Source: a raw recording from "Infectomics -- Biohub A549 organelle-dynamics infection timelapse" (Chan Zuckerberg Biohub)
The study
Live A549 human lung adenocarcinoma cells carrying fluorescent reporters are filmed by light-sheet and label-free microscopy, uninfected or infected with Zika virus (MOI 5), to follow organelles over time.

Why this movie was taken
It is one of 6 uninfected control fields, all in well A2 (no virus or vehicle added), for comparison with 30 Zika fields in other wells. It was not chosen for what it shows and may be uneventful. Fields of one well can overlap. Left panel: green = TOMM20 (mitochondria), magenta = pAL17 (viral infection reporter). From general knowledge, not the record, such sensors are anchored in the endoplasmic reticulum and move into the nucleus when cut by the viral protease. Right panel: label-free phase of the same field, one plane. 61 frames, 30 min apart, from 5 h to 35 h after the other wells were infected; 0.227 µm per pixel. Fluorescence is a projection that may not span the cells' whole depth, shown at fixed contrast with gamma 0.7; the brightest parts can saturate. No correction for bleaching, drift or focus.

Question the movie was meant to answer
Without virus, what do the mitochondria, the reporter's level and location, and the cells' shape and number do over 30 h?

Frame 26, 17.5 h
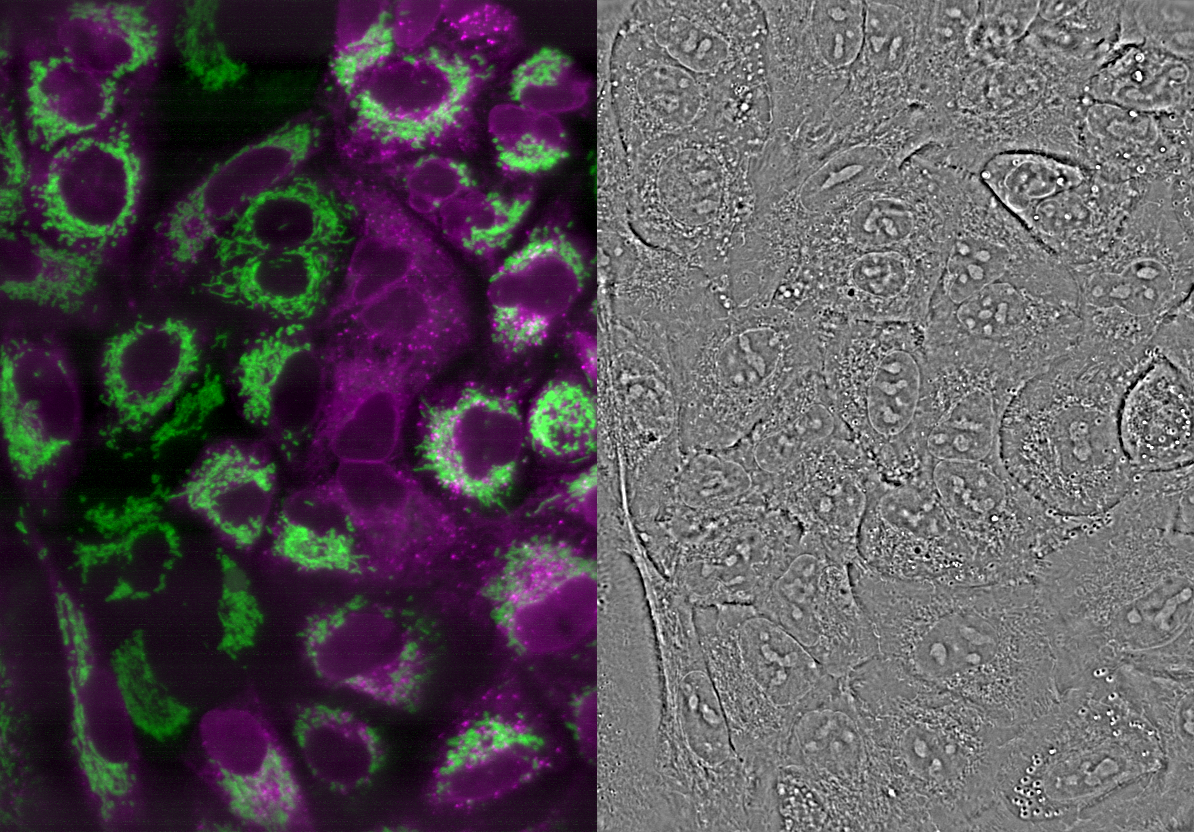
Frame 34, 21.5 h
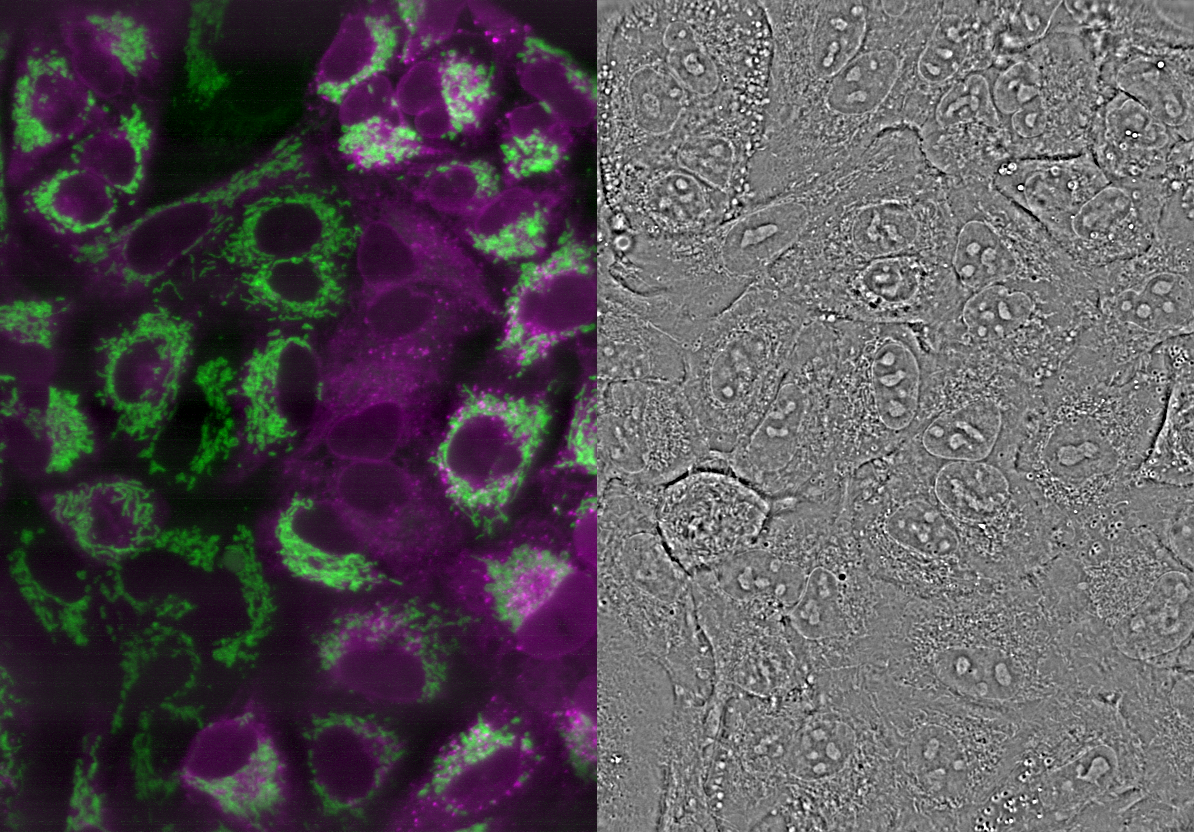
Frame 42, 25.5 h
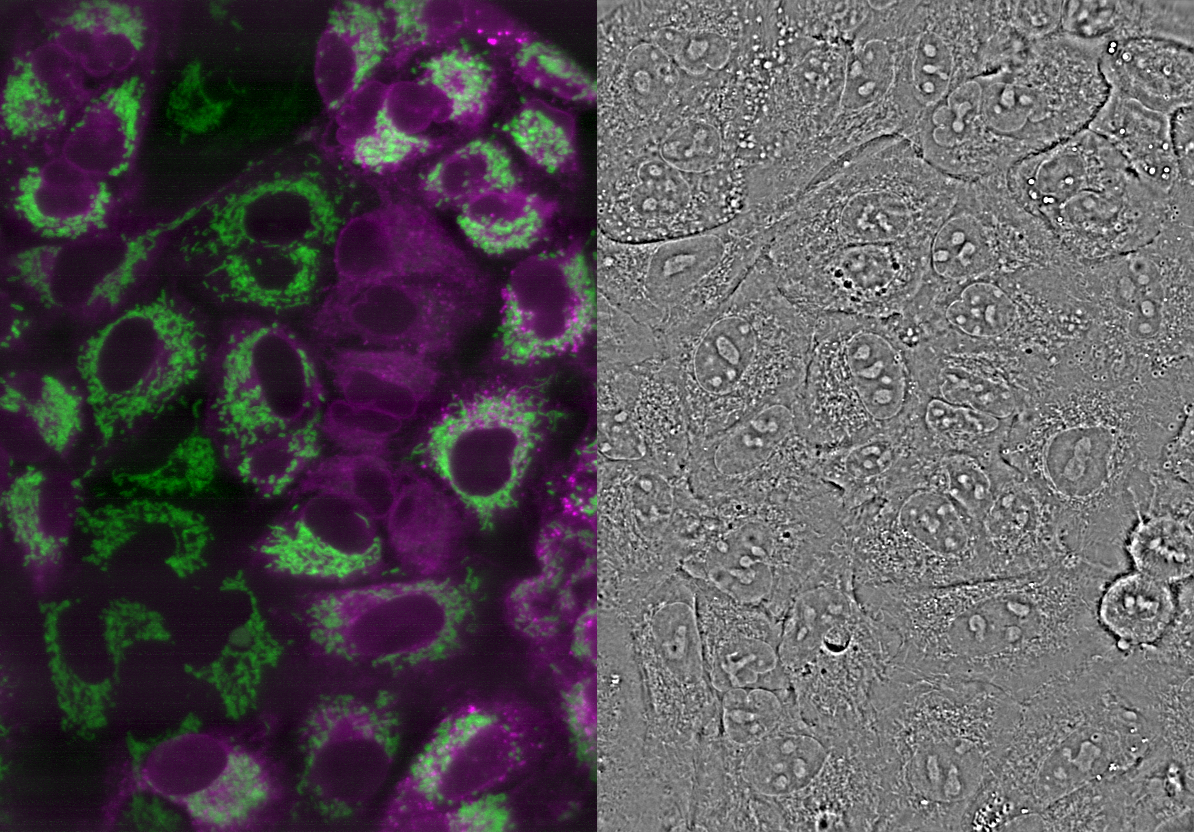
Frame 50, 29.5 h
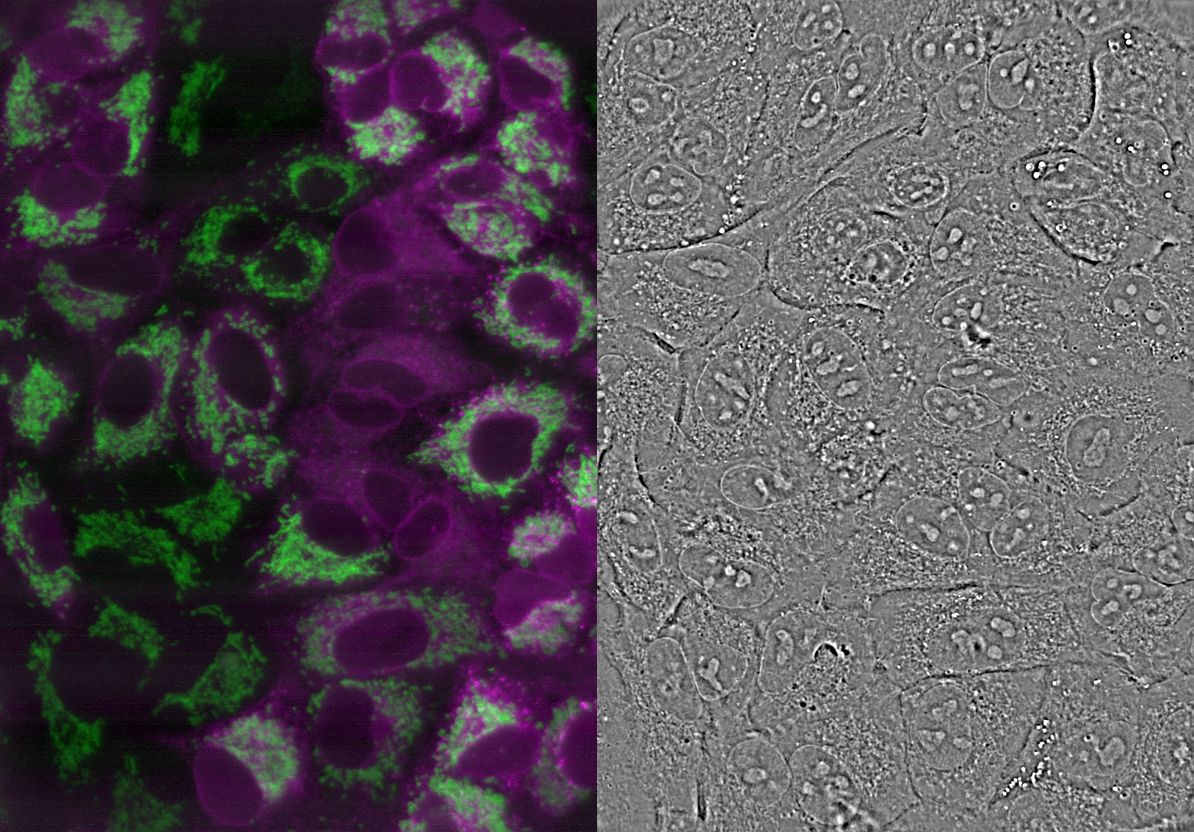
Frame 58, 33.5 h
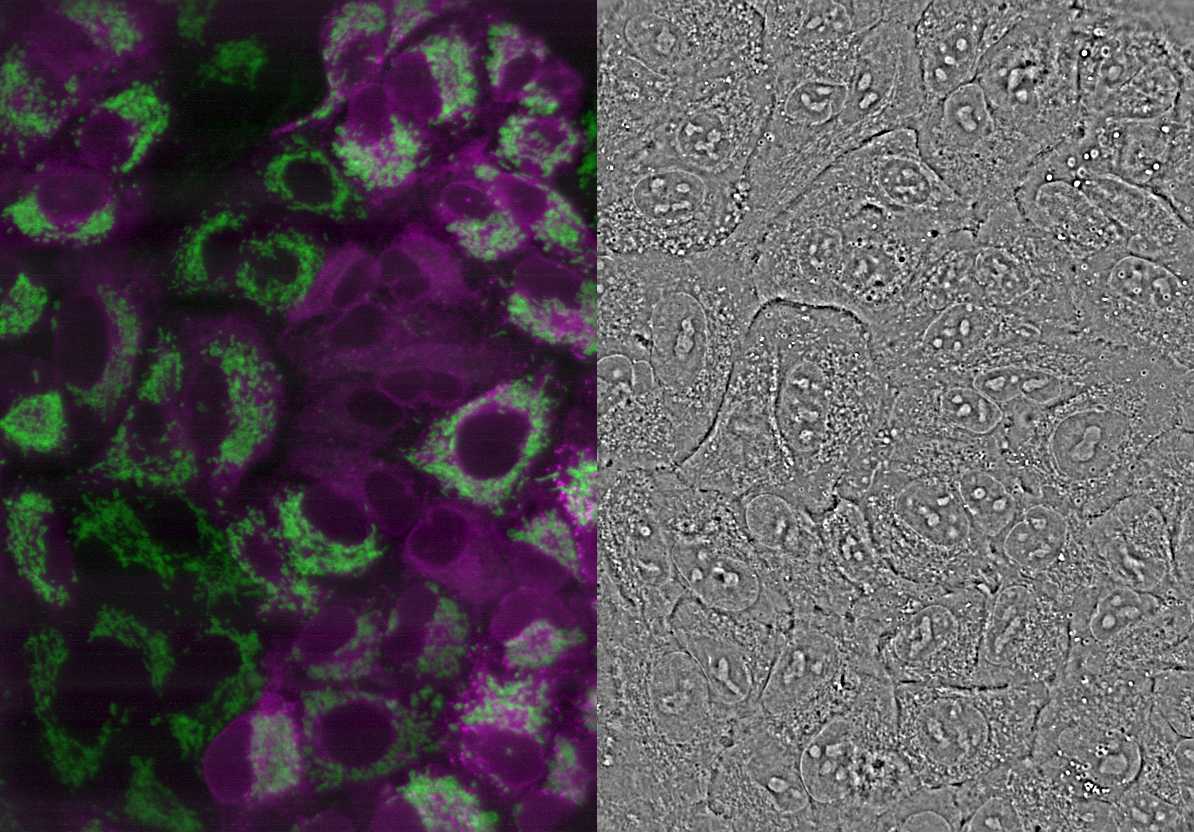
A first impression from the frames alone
Smooth round body lodged among the mitochondria for about 16 h. Seen: from about 17.0 h a dim, homogeneous, sharply rounded body, a few micrometres across, sits within the mitochondrial field of this cell. It recurs at 18.5, 20.0, 23.5, 26.0, 29.0, 32.0 and 33.5 h, moving with the mitochondria. It is smoother than any mitochondrion and brighter than the same cell's dark nucleus, so it does not look like a micronucleus excluding both markers. The notes do not mention it. Inference: it could be an engulfed dead-cell fragment, an autolysosome or autofluorescent residual body, a large TOMM20 aggregate, or a swollen mitochondrion. It appears a few hours after a blebbing division nearby, which may be coincidence.

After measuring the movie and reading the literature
Lung cancer cell may hold shrinking swallowed debris
In an uninfected dish, one lung cancer cell abruptly gained a smooth 5-micrometre ball that glowed in both colours and stayed with it for at least 18 hours while it shrank and a clear space appeared around it; this looks like a swallowed scrap of another cell being digested, but neither the swallowing nor the digestion was tested.

What cannot be tested comes first. There is no z-stack, so I cannot prove that the body is inside the cell. There is no lysosome, membrane or DNA marker and no unlabelled control, so engulfment, digestion and a dead donor are inferred. Everything rests on 1 body in 1 cell.

The observation itself is real. A smooth round body is absent from the projection at 16.5 h, present at full size at 17.0 h, and still there at 35.0 h, at least 18 h.

Three features were missed by the first reader. The body carries magenta as well as green, in 29 of 29 measured frames. The host's mitochondria have essentially no magenta, and a reporter-positive nucleus has little green, so this is not simple bleed-through, and a swollen mitochondrion or TOMM20 aggregate is unlikely. Second, phase shows a granular sphere, and from 23.5 h a dark crescent beside it: 0-20 dark pixels in 13 of 13 earlier frames, 68-109 in 14 of 14 frames from 24.5 to 31 h. It weakened at 32-33.5 h and returned. Third, it shrinks from 4.95 to 3.82 µm. It does not dim per area, so condensation is as possible as digestion.

Movement is weaker evidence than I first reported. My first test masked the body with a disc that moved with it. With the body left out, its steps follow the host's mitochondria moderately (r about 0.6-0.76) and the nucleus weakly (about 0.35); distant patches give -0.43 to 0.17. It stays with the host, but also moves within it.

The best explanation is an engulfed fragment of another, probably dead, cell held in a vacuole (about 70%). Phase hints at arrival: a rough object left of the host nucleus at 16.0 h, over it at 16.5 h, and the body on its right at 17.0 h. That object is barely above background in fluorescence, which counts against the link. The main rivals are a large autolysosome or autofluorescent residual body of the host, and debris held on or in a pocket of the cell. Projection could cause the second and could make onset look abrupt; it does not explain agreement of two colours and phase.

It was not matched in 0 of 4 other movies, with a detector tuned on this body, so frequency is unknown.

The record has no paper. Slow phagosome maturation in amateur phagocytes (PMC3485219), ingestion of dead cells by airway epithelium and long shrinkage in entotic vacuoles are established. What is left as new is one long-followed spontaneous case. The late crescent is its only unusual feature and may reflect focus in a single phase plane.

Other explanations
(a) The host's own autolysosome or autofluorescent residual body, about 14%. For: both colours, persistence, vacuole; not excluded without an unlabelled control. Against: 5 µm at first sight, then shrinking.
(b) Debris or a fragment held in a pocket or on top of the cell, not taken in, about 8%. For: no z-stack, modest movement agreement. Against: at least 18 h in place, mitochondria parting around it, the crescent space.
(c) Small living fragment or bleb taken in (entosis-like), about 6%. Not separable without a death marker.
(d) TOMM20 aggregate or swollen mitochondrion, about 2%. Against: magenta where mitochondria have essentially none, granular phase, crescent.
(e) Micronucleus, <1%. Against: green and magenta both above the host's.
(f) Artefact: very unlikely. Projection can place something above the cell onto it (that is rival b) and can make onset look abrupt, and one phase plane can hide an earlier crescent. But two fluorescence channels and the separately recorded phase image agree in position over many frames, and local movement rules out a fixed optical spot. No averaging is known; saturation is not involved at these grey levels.
The blebbing division (frames 17-20) probably produced the host cell as a daughter (by eye); no shed fragment was seen.

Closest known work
Nearest opened: PMC3485219 (passages): maturation of phagosomes carrying apoptotic-type cargo in non-professional smooth muscle cells. Same: slow processing by an amateur phagocyte. Differs: aged red cells, pulse-chase, markers.
PMC5624876 (passages): entosis in A431 and MCF7; inner cell shrinks in a vacuole, last remnant stage >24 h. Same: shrinkage in a vacuole over many hours. Differs: whole living cells.
PMC7448217 (passages): airway epithelial cells ingest apoptotic cells. Differs: uptake assays, no following of one corpse; no A549 passage came up.
PMC4922577 (passages): fly follicle epithelium processes engulfed germline vesicles. Differs: organism, markers.
PMC11024195 (opened for keywords, no match; abstract): probe for acidification of engulfed cells.
PMC5505699 (abstract only): mitosis-driven entosis. PMC5712531 (abstract only): epithelial cells engulf apoptotic cells.
Left as new: one spontaneous case in unstimulated A549, with size and phase followed for many hours.

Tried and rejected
- First masked movement test (r = 0.90, 0.76): withdrawn as biased; replaced by a check, which is weaker.
- Origin before frame 25: only candidates, no continuous fluorescent track.
- Bright green debris at frame 9 as source: 8 h earlier, not traceable; green saturated, so no ratio match.
- Other explanation of onset by a second dim spot at frame 25 (about x55, y542): elsewhere, gone at frame 26.
- Dark phase vacuoles elsewhere: common, none of 13 held such a body.

